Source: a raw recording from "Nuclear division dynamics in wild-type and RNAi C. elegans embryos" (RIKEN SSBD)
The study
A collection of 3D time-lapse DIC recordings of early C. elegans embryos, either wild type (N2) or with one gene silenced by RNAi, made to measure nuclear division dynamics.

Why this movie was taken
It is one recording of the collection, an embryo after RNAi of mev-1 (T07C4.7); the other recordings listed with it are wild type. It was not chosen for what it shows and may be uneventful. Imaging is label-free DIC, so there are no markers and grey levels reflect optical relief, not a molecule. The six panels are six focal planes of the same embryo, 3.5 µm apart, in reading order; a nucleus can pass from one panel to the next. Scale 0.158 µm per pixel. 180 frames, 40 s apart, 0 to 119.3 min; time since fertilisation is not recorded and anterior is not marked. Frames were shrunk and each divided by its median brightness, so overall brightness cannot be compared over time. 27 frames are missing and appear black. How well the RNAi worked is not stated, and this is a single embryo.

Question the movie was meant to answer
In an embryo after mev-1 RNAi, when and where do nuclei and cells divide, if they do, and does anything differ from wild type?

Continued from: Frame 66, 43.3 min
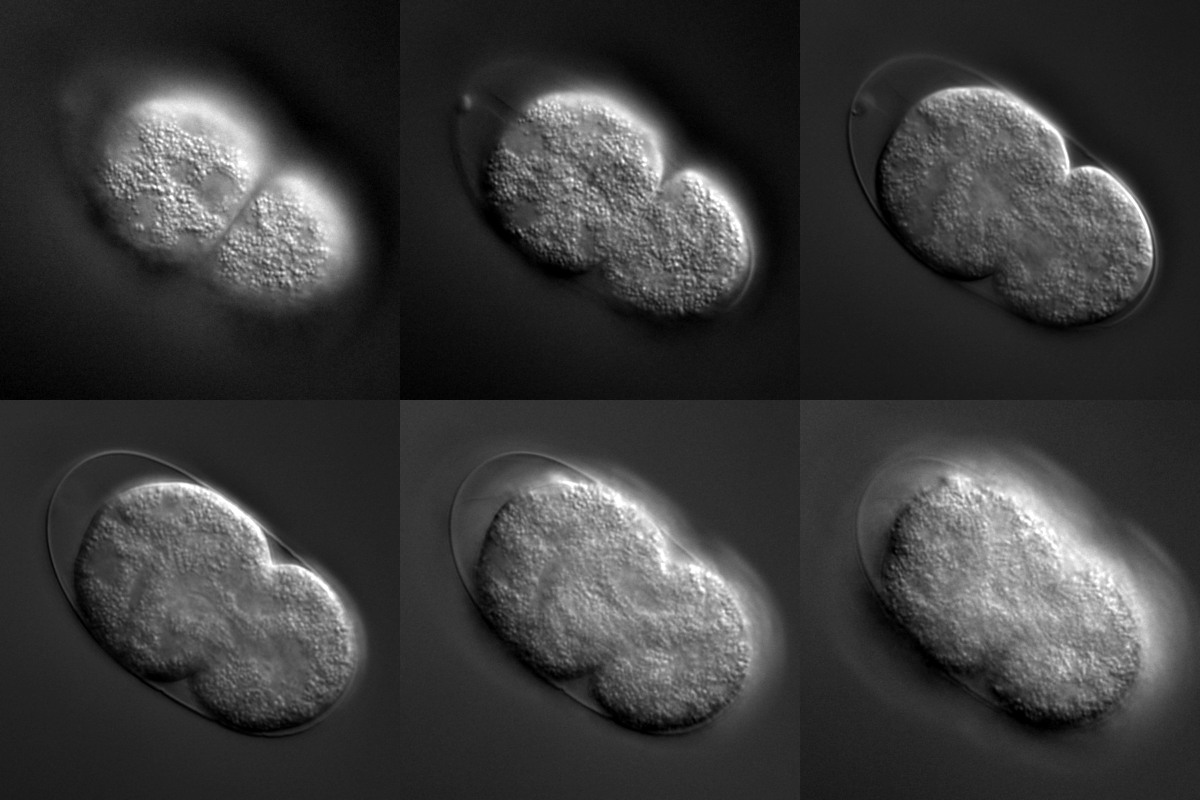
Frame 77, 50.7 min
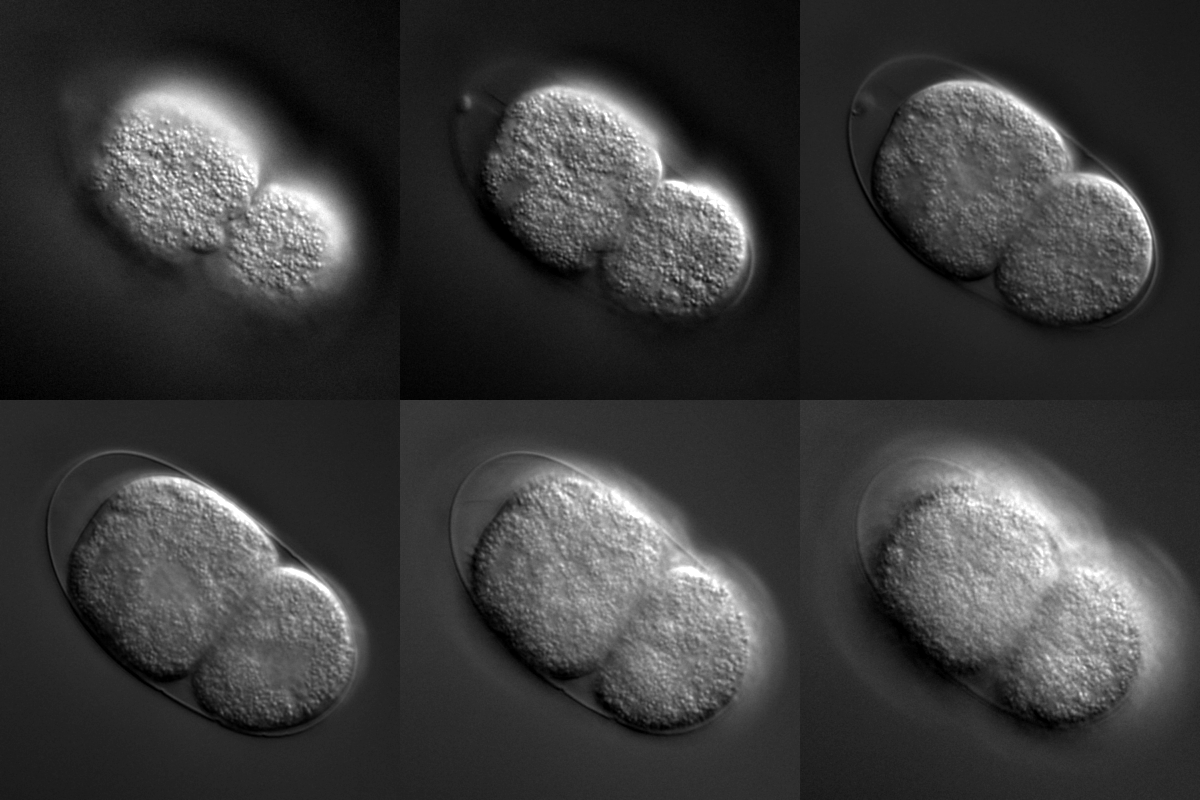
The embryo has reached two cells: cytokinesis has gone through in every plane, and the furrow did not regress. A boundary reaches between the cells in the third plane by 46.0 min, but yolk-poor cytoplasm still seems to link them in the fourth and fifth planes at 46.7 min. From 48.0 min the boundary crosses all six planes, although DIC cannot show whether a thin midbody bridge persists. The larger cell is presumably AB and the smaller P1. Both then round up, shortening their contact in the shallowest plane.

The larger cell shows granules radiating from a clear centre at 46.0 min, probably a telophase aster. By 50.7 min each cell holds one smooth central patch, roughly 7 µm across in AB and elongated in P1. These are probably reforming nuclei with their centrosomes, though no sharp envelope is visible.

Most cortical clear patches disappear as granules spread evenly, leaving a small one near AB's anterior edge, and granule movement calms from about 47 min, as expected when a cell leaves mitosis. Mitosis was late, but it ends in a normally asymmetric pair.

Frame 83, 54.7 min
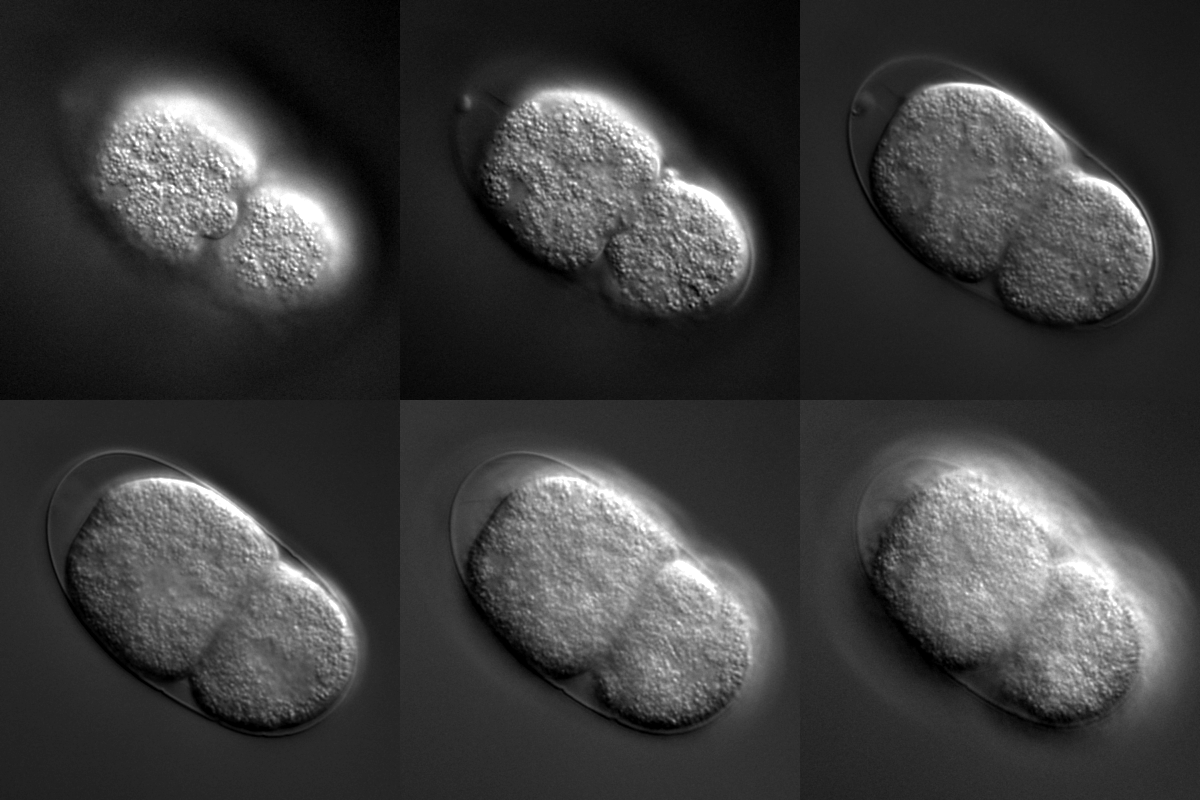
The embryo stays at two cells, but its nuclei are not becoming clearly visible as expected after telophase. The central yolk-poor patches in AB and P1 grow more diffuse instead of gaining smooth, sharp edges, which weakens the reading of them as reforming nuclei. They may be mainly astral or centrosomal cytoplasm: granules in AB briefly appear radially arranged at 51.3 min. About 12 min after furrowing began, wild-type cells in this collection already hold obvious round nuclei. Small or out-of-plane nuclei remain possible, so failed reassembly is not established.

AB's cortex is still active. Beside P1 in the shallowest plane, it pushes out a rounded, granule-filled lobe that grows to about 5 µm by 54.7 min, probably from uneven actomyosin tension. Deeper, the cells flatten together slightly and their notch becomes shallower. The small clear patch near AB's anterior edge persists. No second furrow is evident, and the cause remains uncertain.

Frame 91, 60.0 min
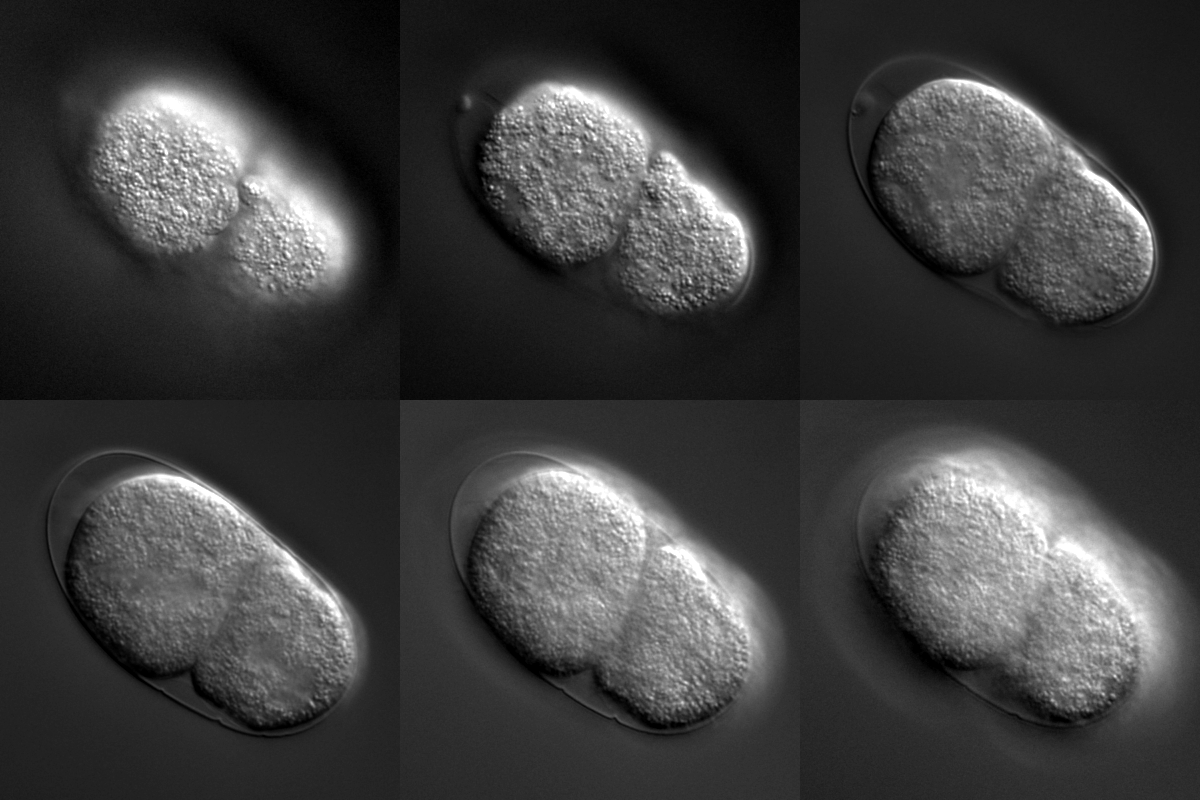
The two cells are still undivided, but their cortices are reshaping and cytoplasm is shifting along the contact. AB's lobe shrinks by 56.7 min and is gone by 60.0 min, leaving a smooth, rounder edge. As AB draws back, P1 pushes its own granule-filled lobe, about 4 µm wide, into the space at the opposite end of the contact; it is evident from about 57.3 min in the two shallowest planes. AB's lobe was therefore a temporary bulge, not a new cell. Uneven actomyosin tension probably drives both changes, with pressure filling whichever cortex is weaker. AB's rounding could also mean cortical stiffening toward mitosis, but no furrow or resolved spindle supports that.

AB's central yolk-poor zone stays diffuse, while P1's elongated posterior patch fades and a more compact, rounder zone shows nearer its centre by 60.0 min, possibly a nucleus beginning to re-form. About 17 min after furrowing began, wild-type AB would already have divided: in this collection it cleaves 12–15 min after the first furrow. A nuclear or cell-cycle defect therefore looks likely, though its link to mev-1 remains unproven.

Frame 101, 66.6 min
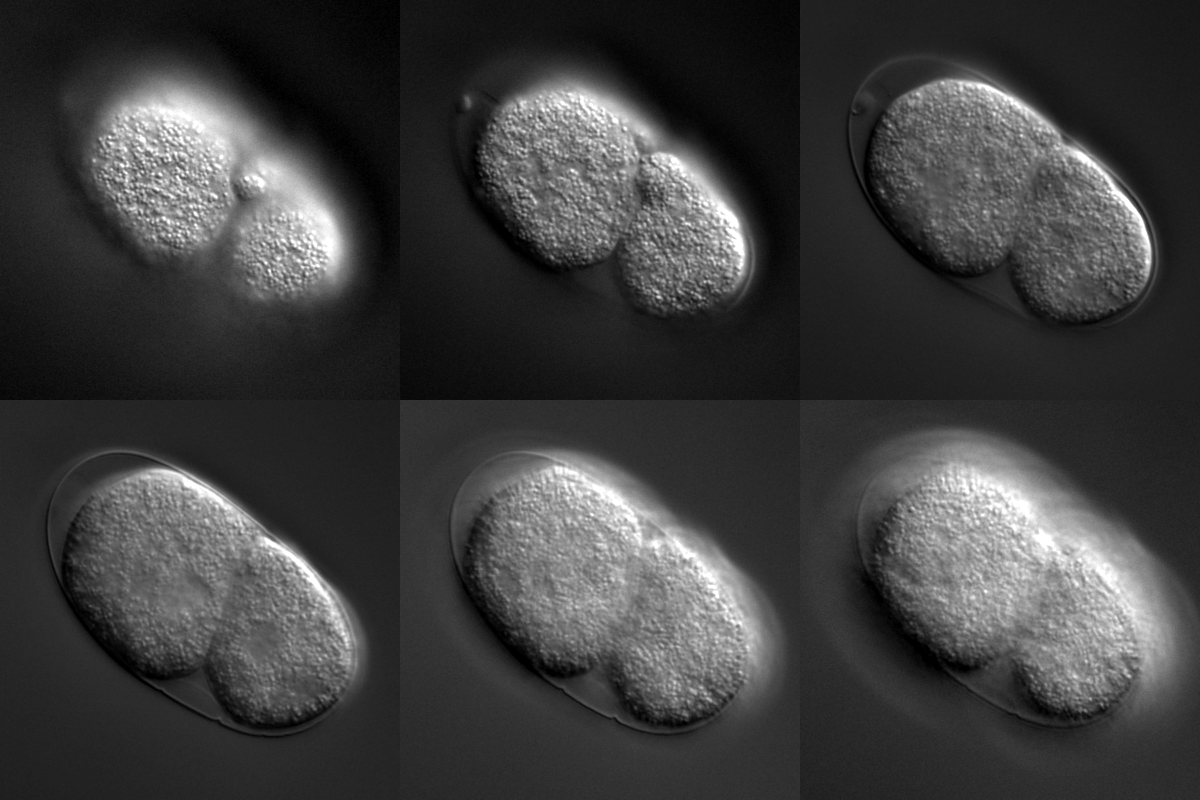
P1 and AB remain undivided about 24 min after their furrow began, so the delay has grown well beyond the usual wild-type two-cell stage. Their cortices remain active. In the shallowest plane, P1's granule-filled lobe rounds into a ball about 4 µm wide, which looks separate from both cells from about 62 min. In the second plane it still joins P1 through a broad base, so this is probably a bleb-like protrusion rather than a daughter cell. Actomyosin tension around its base could be narrowing it, but pinching off is not shown.

P1 also draws in on the opposite side of the contact, deepening the notch by about 2 µm in the third and fourth planes, while AB bulges slightly toward its anterior end. Cortical tension is probably rebalancing, without a new furrow.

P1's clear zone has become compact and round, about 6 µm across in the fourth plane, and it stays in place. It is probably a small re-formed nucleus: wild-type P1 nuclei in this collection are larger, about 8–9 µm, and no envelope is resolved here. AB's zone remains diffuse, with no nuclear edge or spindle shape. P1 may therefore have left mitosis and then paused, whether from mev-1 loss or imaging damage.

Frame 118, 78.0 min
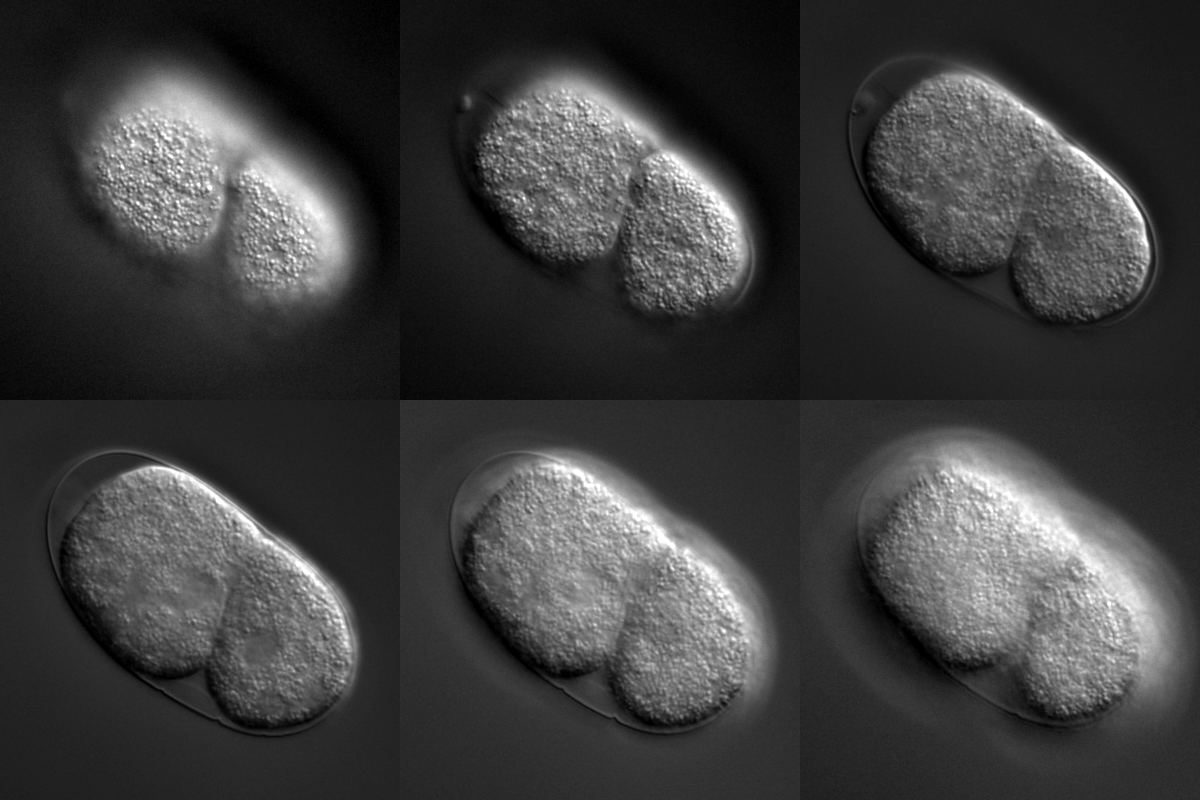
P1 is reabsorbing its lobe, while neither it nor AB divides. In the shallowest plane the ball first gains a visible link to P1 at about 68.6 min, broadens into P1's tapered end by 72–74 min, and by 78.0 min has blended into one elongated cell edge alongside AB. This confirms a bleb-like protrusion rather than a daughter cell. Actomyosin probably reassembled beneath the bulging membrane and drew it back, so the cortex can still contract and recover.

Inside AB, yolk granules are separating again: irregular clear patches and streaks grow more obvious in the second to fourth planes. The zygote showed similar sorting before its late cleavage, but its granules were then churning, whereas AB's now shift far less between frames, so a comparable active mitosis is unlikely. P1 keeps its round clear zone, about 6 µm across, in the fourth plane, with a rim nearly as crisp as the pronuclei had, which favours a small nucleus held in interphase or prophase.

Roughly 35 min after furrowing began, the cell cycle is severely delayed or stalled, but the cause remains open.

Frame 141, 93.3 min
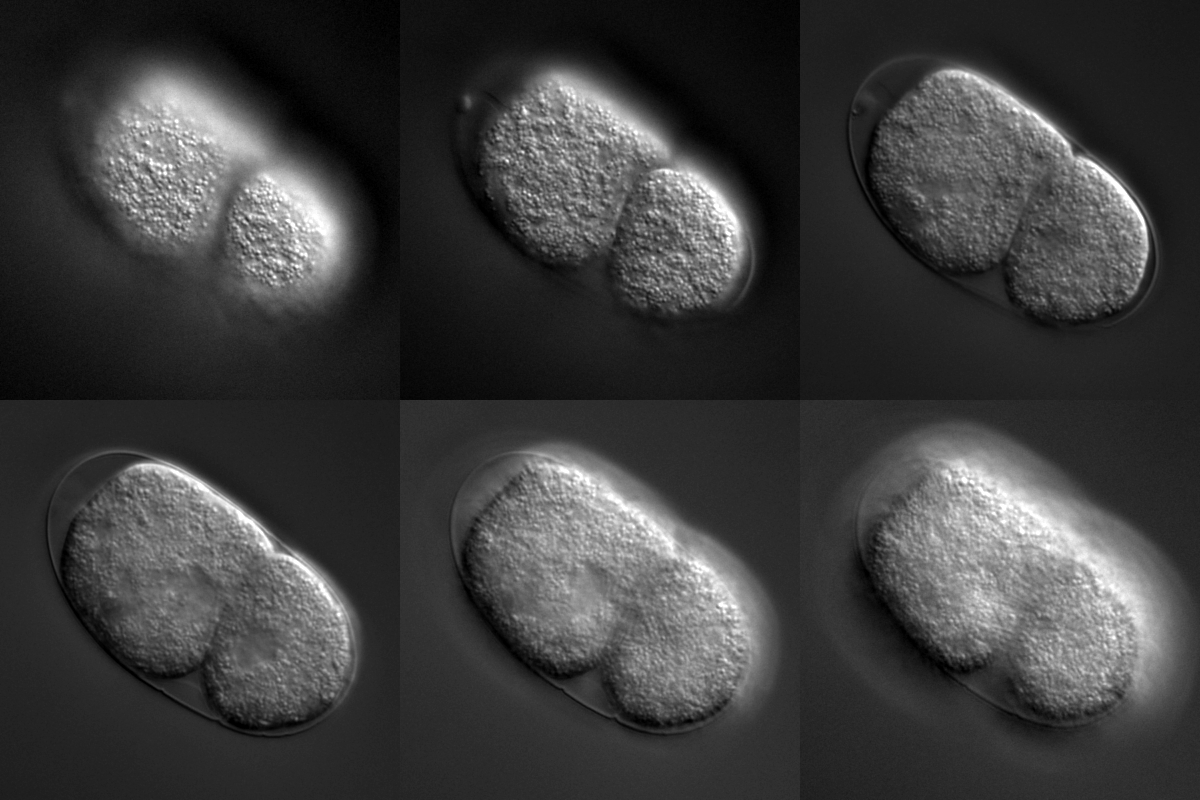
P1 has finished taking back its lobe, and the two cells are resettling against each other without dividing. In the shallowest planes P1's tapered end shortens, mostly by about 83–88 min, until the cell is round. AB spreads into the space it leaves, so that end of the contact moves about 4 µm toward the posterior in the third plane. Cortical tension has probably rounded P1 while AB's cytoplasm was pushed into the freed room.

Inside AB, a diffuse yolk-poor zone grows beside the contact in the fourth and fifth planes, clearest from 88.0 min. It has no nuclear edge or spindle shape, so disordered cytoskeleton or slow granule sorting is likelier than normal mitosis. P1 keeps its small, rounded central zone in the same place, probably a nucleus that is neither growing much nor breaking down.

The boundary becomes hard to follow in the two deepest planes. It has probably tilted, though partial furrow regression cannot be excluded; it stays clear in the shallower planes. Some 50 min after the only furrow began, arrest looks likely, with its cause still unresolved.

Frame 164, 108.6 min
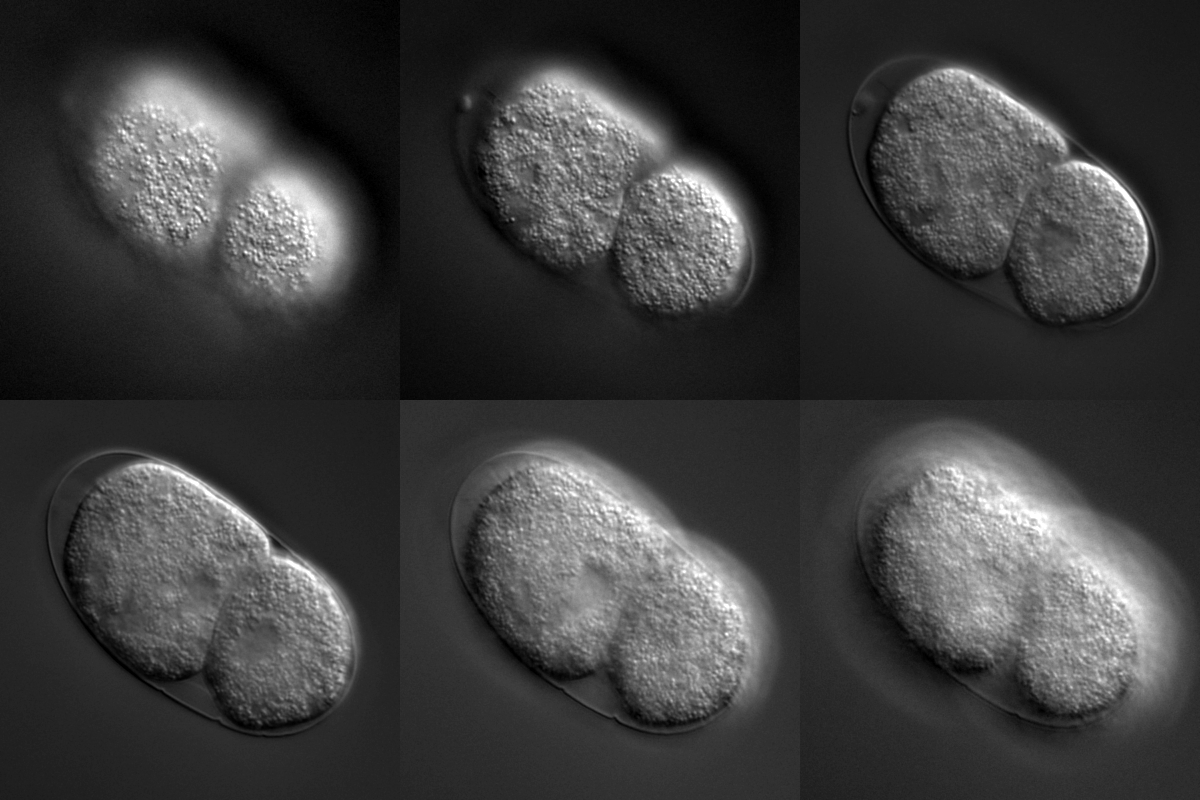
P1 and AB hold at two cells, about 66 min after their furrow began, while their cytoplasm keeps slowly sorting. P1 rounds further and the notch beside AB sharpens in the second and third planes, suggesting that P1's cortex still holds tension. The boundary is easier to follow in the fifth plane from 96.0 min and partly visible in the sixth by 108.6 min. This weakens the earlier possibility of furrow regression; tilt or focus more likely hid it.

Yolk granules gather into clusters with clear gaps between them just under both cortices, most obviously after about 103 min. P1's probable nucleus now shows in the third as well as the fourth plane, so it has enlarged or moved shallower, and AB's soft-edged zone persists beside the contact. No spindle shape appears in either cell. Granules shift less from frame to frame than in the first mitosis, most clearly in P1, so weak cytoplasmic mixing or a disordered cytoskeleton could allow this clustering without cell-cycle progress. Arrest is now the best reading, though mev-1 loss and imaging damage remain indistinguishable.

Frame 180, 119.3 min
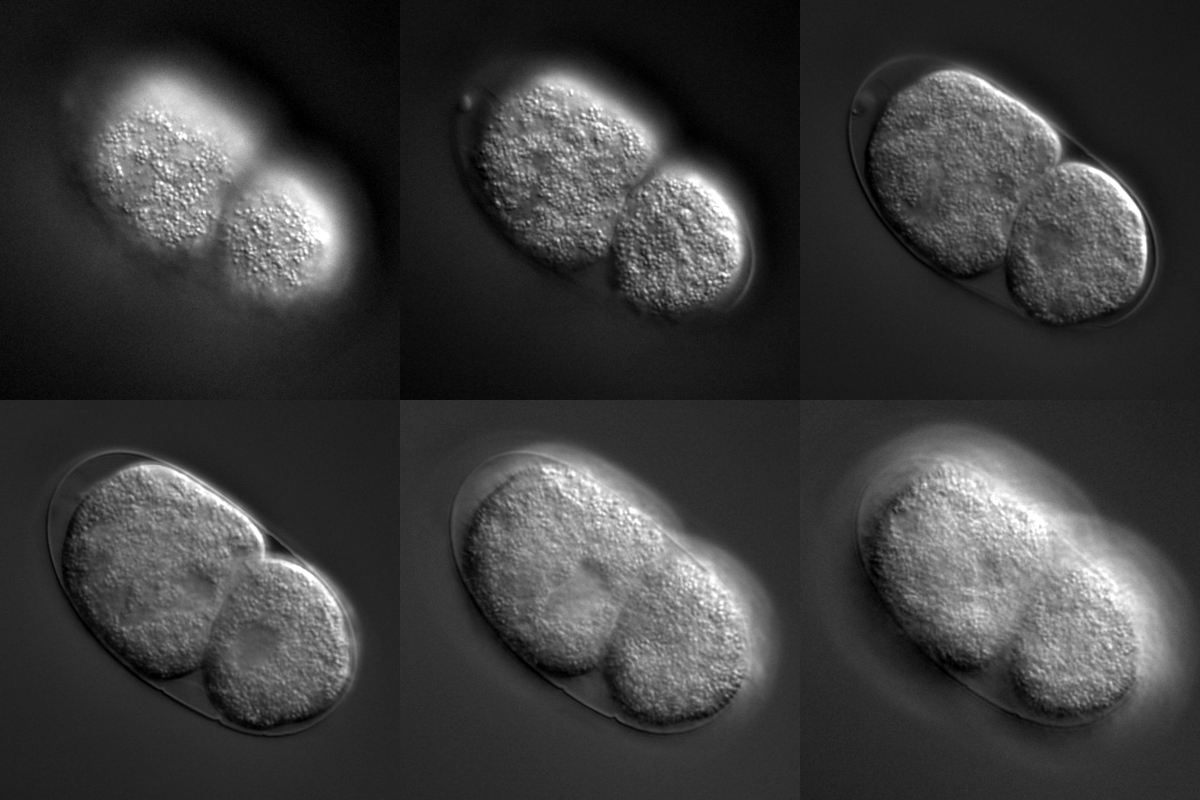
AB and P1 reach the end of the recording still as two cells, about 77 min after their only cleavage began, when a wild-type embryo would usually have two dozen cells or more. Yolk keeps sorting in AB: in the shallowest plane its granules draw into clumps and chains separated by wider clear gaps, and its yolk-poor zone beside P1 broadens modestly in the fifth plane. This is probably granule aggregation in poorly mixed cytoplasm rather than mitotic progress. P1 keeps its rounded clear zone, about 6–8 µm across, in the third and fourth planes; a small nucleus is the likeliest identity, although no envelope or chromatin is resolved. AB shows no clear nucleus, and neither cell shows a spindle or furrow.

AB's shoulder rounds beside P1, deepening the notch by about 1 µm in the third and fourth planes, so the cells stay distinct and some cortical tension may remain.

Overall, one late but asymmetric division was followed by apparent arrest. Respiratory failure after mev-1 RNAi could explain this, but so could photodamage or poor embryo health; one embryo cannot decide.

